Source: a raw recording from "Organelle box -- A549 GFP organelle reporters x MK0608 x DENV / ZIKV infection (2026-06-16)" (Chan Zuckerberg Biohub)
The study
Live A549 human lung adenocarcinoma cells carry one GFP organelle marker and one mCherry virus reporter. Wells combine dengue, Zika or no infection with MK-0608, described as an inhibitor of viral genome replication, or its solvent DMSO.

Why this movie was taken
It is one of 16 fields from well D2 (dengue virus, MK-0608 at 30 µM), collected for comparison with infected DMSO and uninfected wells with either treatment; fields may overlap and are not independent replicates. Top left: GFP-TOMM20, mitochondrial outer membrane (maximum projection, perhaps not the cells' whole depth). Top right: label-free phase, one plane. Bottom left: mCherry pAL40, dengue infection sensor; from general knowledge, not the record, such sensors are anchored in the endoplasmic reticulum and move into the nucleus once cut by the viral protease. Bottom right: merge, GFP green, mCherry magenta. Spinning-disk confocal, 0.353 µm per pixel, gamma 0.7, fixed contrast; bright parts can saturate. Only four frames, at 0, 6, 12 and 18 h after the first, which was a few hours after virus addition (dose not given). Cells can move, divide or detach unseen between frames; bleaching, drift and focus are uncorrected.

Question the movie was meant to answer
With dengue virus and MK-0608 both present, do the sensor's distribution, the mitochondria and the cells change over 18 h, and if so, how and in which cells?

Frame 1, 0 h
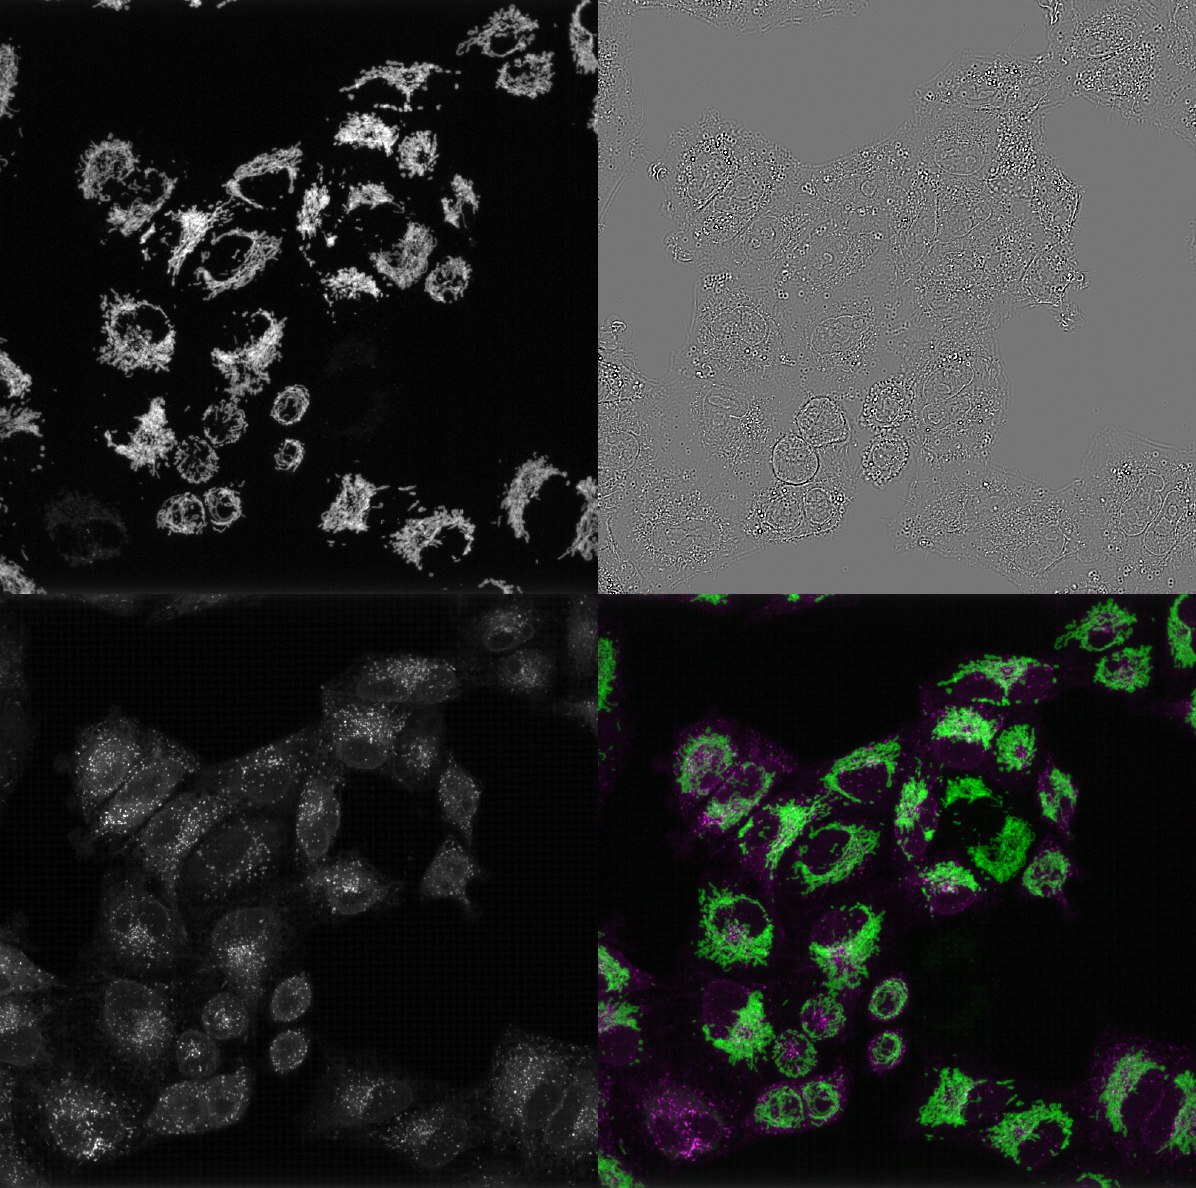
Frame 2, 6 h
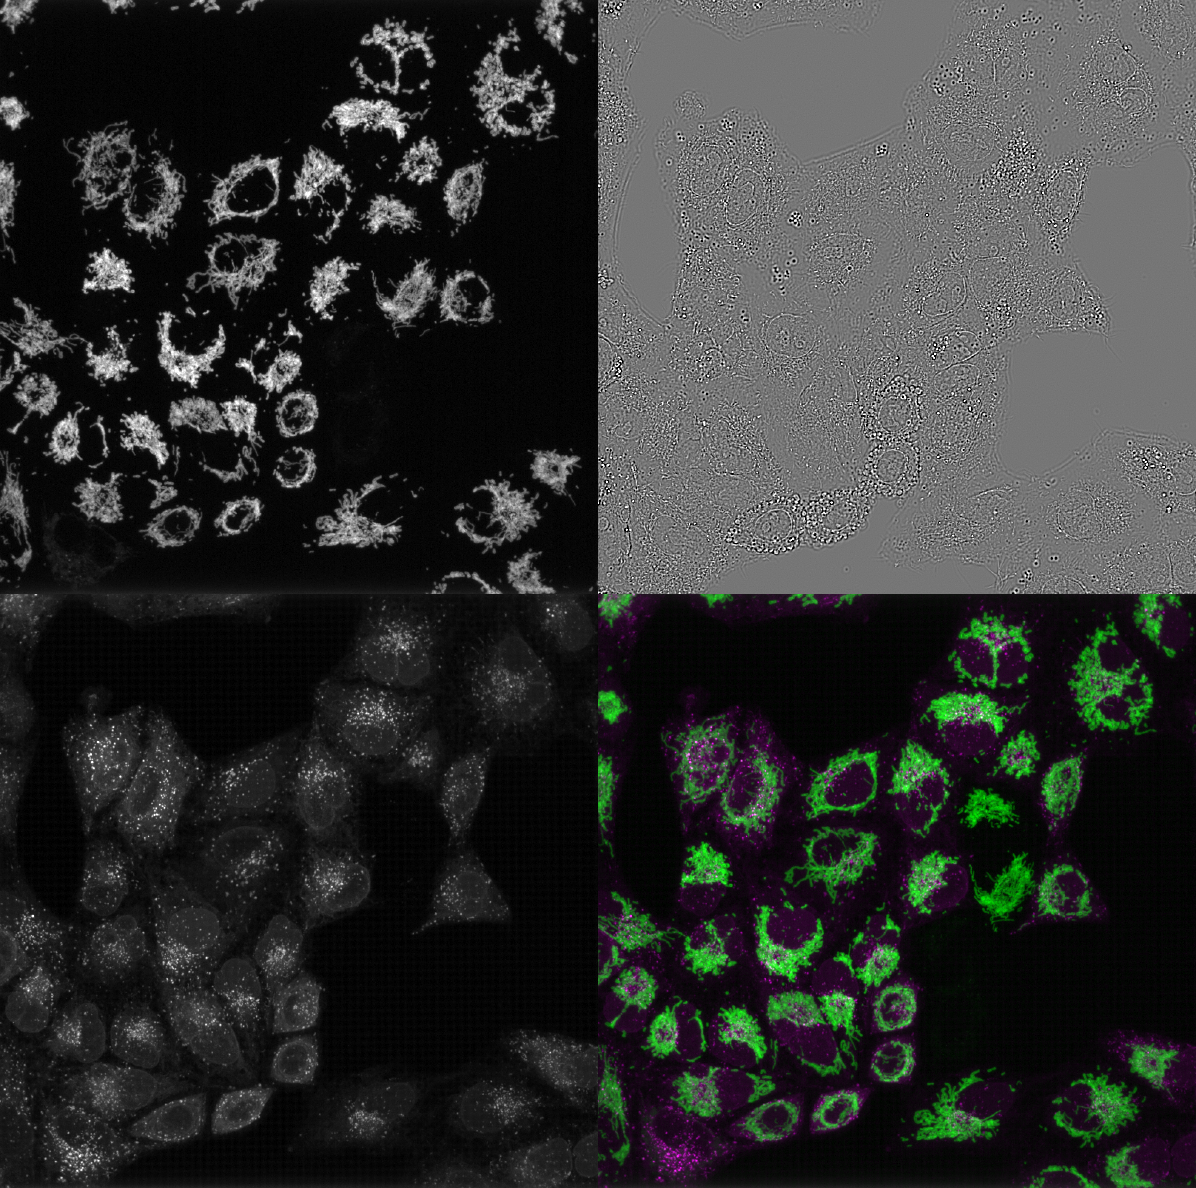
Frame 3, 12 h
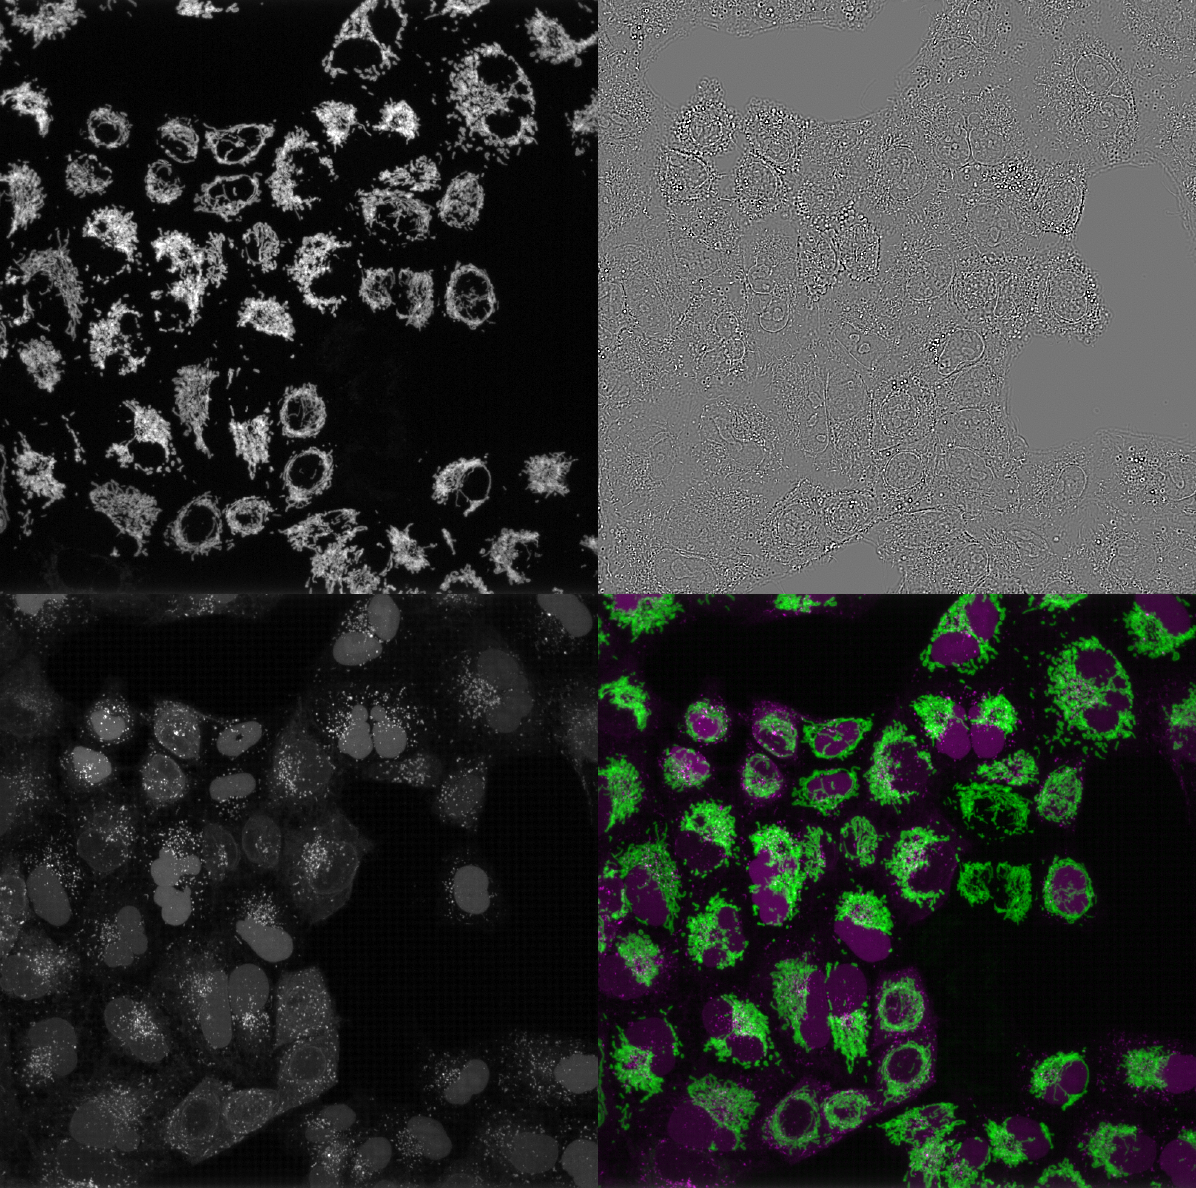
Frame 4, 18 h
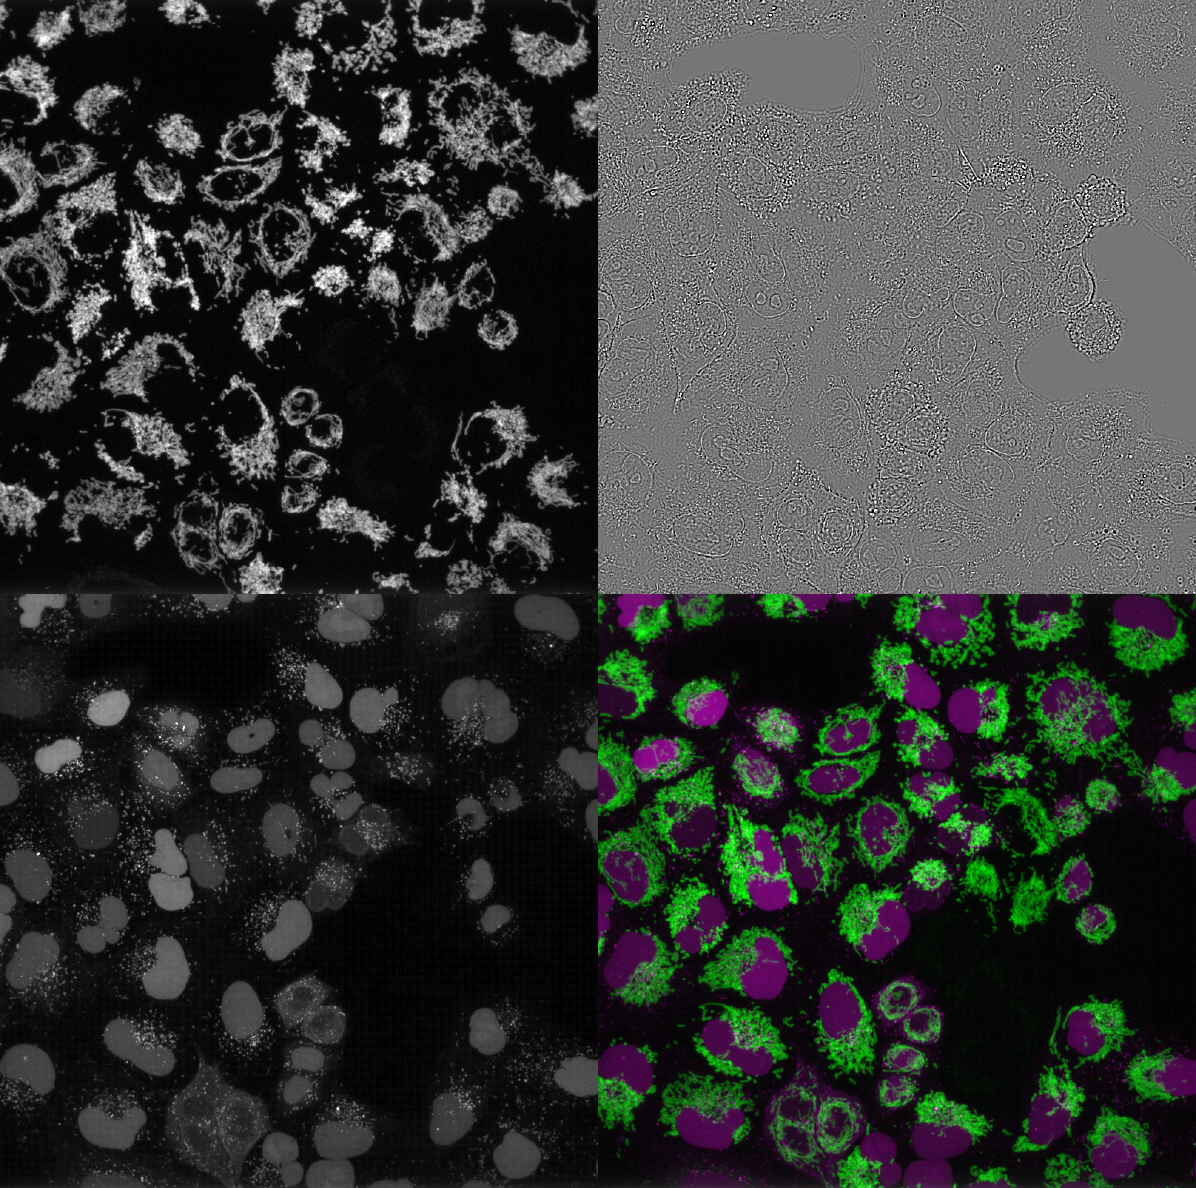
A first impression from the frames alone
Sensor filling starts late and continues despite MK-0608, instead of a small early plateau. At 0 and 6 h the sensor is mainly cytoplasmic; about twenty nuclei are filled by 12 h and nearly fifty by 18 h, some still brightening. If only incoming genomes were translated, protease should stay low or decline, giving early, modest cleavage. A long lag followed by broad filling fits leaky replication, loss of drug effect, slow drug activation, or slow cumulative cutting by a little stable protease. The frames cannot separate these, and the sensor may saturate as a yes/no readout even when replication is strongly reduced.

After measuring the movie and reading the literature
Antiviral delays, but doesn't stop, dengue sensor switching
In two views of one dengue-infected well given the replication inhibitor MK-0608, 98 of 119 measured nuclei had taken up the infection sensor by 18 h, about as many as in one infected well without drug (87 of 98), but roughly 4-7 hours later.

The cause of the delay is untested: viral RNA, NS3, replicate wells, a dose series and hourly frames are not available, and each arm is one well.

What is seen is clear. In the main movie the dengue sensor is cytoplasmic at 0 and 6 h and then enters nuclei, about twenty by 12 h and about fifty by 18 h. Hand-placed measurements in this and a second field of the same well give 2/55 filled at 6 h, 41/91 at 12 h and 98/119 at 18 h. The observation is confirmed.

The first reader had no controls. Two fields of the infected DMSO well fill earlier, 7/46, 73/85 and 87/98 at the same times. The difference is strong at 12 h (p=9e-9, cells as units), not significant at 6 h (p=0.08), and absent at 18 h (p=0.25). Two uninfected fields, one with drug, show no wave by eye or detector; bleaching, saturation and drug toxicity do not explain it. Projection of the mCherry panel is not documented and could shift ratios, but not create a wave that follows virus and time.

The delay's size depends on the measure: 3.8-5.5 h from nuclear counts, 6-7 h from loss of median cytoplasmic sensor. With 6-h sampling, 4-7 h is the honest range.

A lag without drug is ordinary: a similar ER-anchored reporter in U2OS cells starts to move at about 8 h and is half-maximal at about 14 h (PMC9640912). Only the extra shift, with a similar final fraction, is left as new.

On mechanism, incomplete inhibition with slower or later amplification is my best inference (about 0.55). I first took the accelerating loss of cytoplasmic sensor as evidence that protease was rising. A median over cells that switch asynchronously exaggerates this. With the mean, the late acceleration is slight (0.09 to about 0.13 per 6 h), or moderate when the top decile is removed. Protease accumulating from incoming genomes therefore stays open, as the first reader said, and so do slow activation or waning of drug. A published bulk assay in which 11 uM of the same nucleoside nearly abolished Zika antigen (PMC4862633) speaks against easy leakage at 30 uM, though virus and cells differ. A difference between the wells in dose or infection time could also produce the lag.

No paper accompanies the record, and searches found no live sensor time course for dengue with MK-0608. If the drug is the cause, a sensor scored only at 18 h would miss its effect; timing shows it.

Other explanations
1. Well-to-well difference (dose, density, infection time) with little drug effect: cannot be excluded with one well per arm; two fields per arm agree, but they are not replicates. About 0.2.

2. Replication truly blocked, with protease from incoming genomes accumulating slowly until the sensor saturates: not excluded. The acceleration that would argue against a fixed protease pool is weak on mean signal, and a linear rise after a lag, or a threshold sensor, would also fit. About 0.2.

3. Slow drug activation, or drug effect lost after 6-12 h: forms of incomplete inhibition, not separable here. Slow activation alone would predict a normal onset, and onset looks late at 6 h (2/55 v 7/46), but that difference is not significant (p=0.08).

4. Second-round infection: possible for the late fillers; not tested.

5. Drug toxicity, mitosis, bleaching or imaging: no wave in B2_1 or A2_6. Below 0.03 as main cause.

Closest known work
Nearest: PMC9640912 (passages opened). FlavER, an ER-anchored, protease-released NLS reporter in DENV-infected U2OS cells at MOI 10: translocation starts at about 8 hpi, half maximum at about 14 hpi, mock negative. Same: a lag, then filling, without drug, so the lag as such is known. Differs: other cell line and construct; no polymerase-inhibitor arm in the passages read. Left as new: the shift with MK-0608 while the 18 h fraction stays similar.

PMC12336820 (passages opened): live cleavage kinetics start at about 12 hpi for an inefficient site. Same: timing depends on site and infection progress. Differs: no replication inhibitor in the passages read.

PMC4862633 (passages opened): 7DMA (same compound as MK-0608, from general knowledge) against Zika in Vero cells. EC50 1.3-20 uM depending on assay; antigen almost completely blocked at 11 uM; flavivirus EC50s of 5-15 uM quoted. Same: drug class and target. Differs: other virus and cell, no live sensor; its strong block at 11 uM goes against easy escape at 30 uM.

PMC12057363 (opened, no match for 7DMA or A549): fluoro analogue; abstract only used.
PMC5697845 (abstract only): NS3-released nuclear Cre sensor.

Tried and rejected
A first segmentation outlined whole cells and was discarded; only its saturation values are used. The mito-exclusion detector undercounts touching and half-filled nuclei, so nuclei were hand-placed at 6 h (plotting step crashed after ratios printed) and at 12 and 18 h. Some visibly filled nuclei score below 1.5 where the mitochondria lie over or beside bright nuclei, in both arms. No hand-placed count was made for mock at 12-18 h, nor for B2_1; there the detector and viewing are the test.
Withdrawn after checking: a delay of '6-7 h' as the single figure (nuclear counts give 3.8-5.5 h), and accelerating loss as good evidence against a fixed protease pool (weak with the mean).
Projection: the record states maximum projection for GFP only; how the mCherry panel was projected is not given. Projection could add cytoplasm above or below a nucleus and shift ratios, and an unequal focus could bias them, but it cannot by itself produce a virus-dependent, time-dependent wave seen under the same processing. Four frames with 6-h gaps set the precision of the delay.

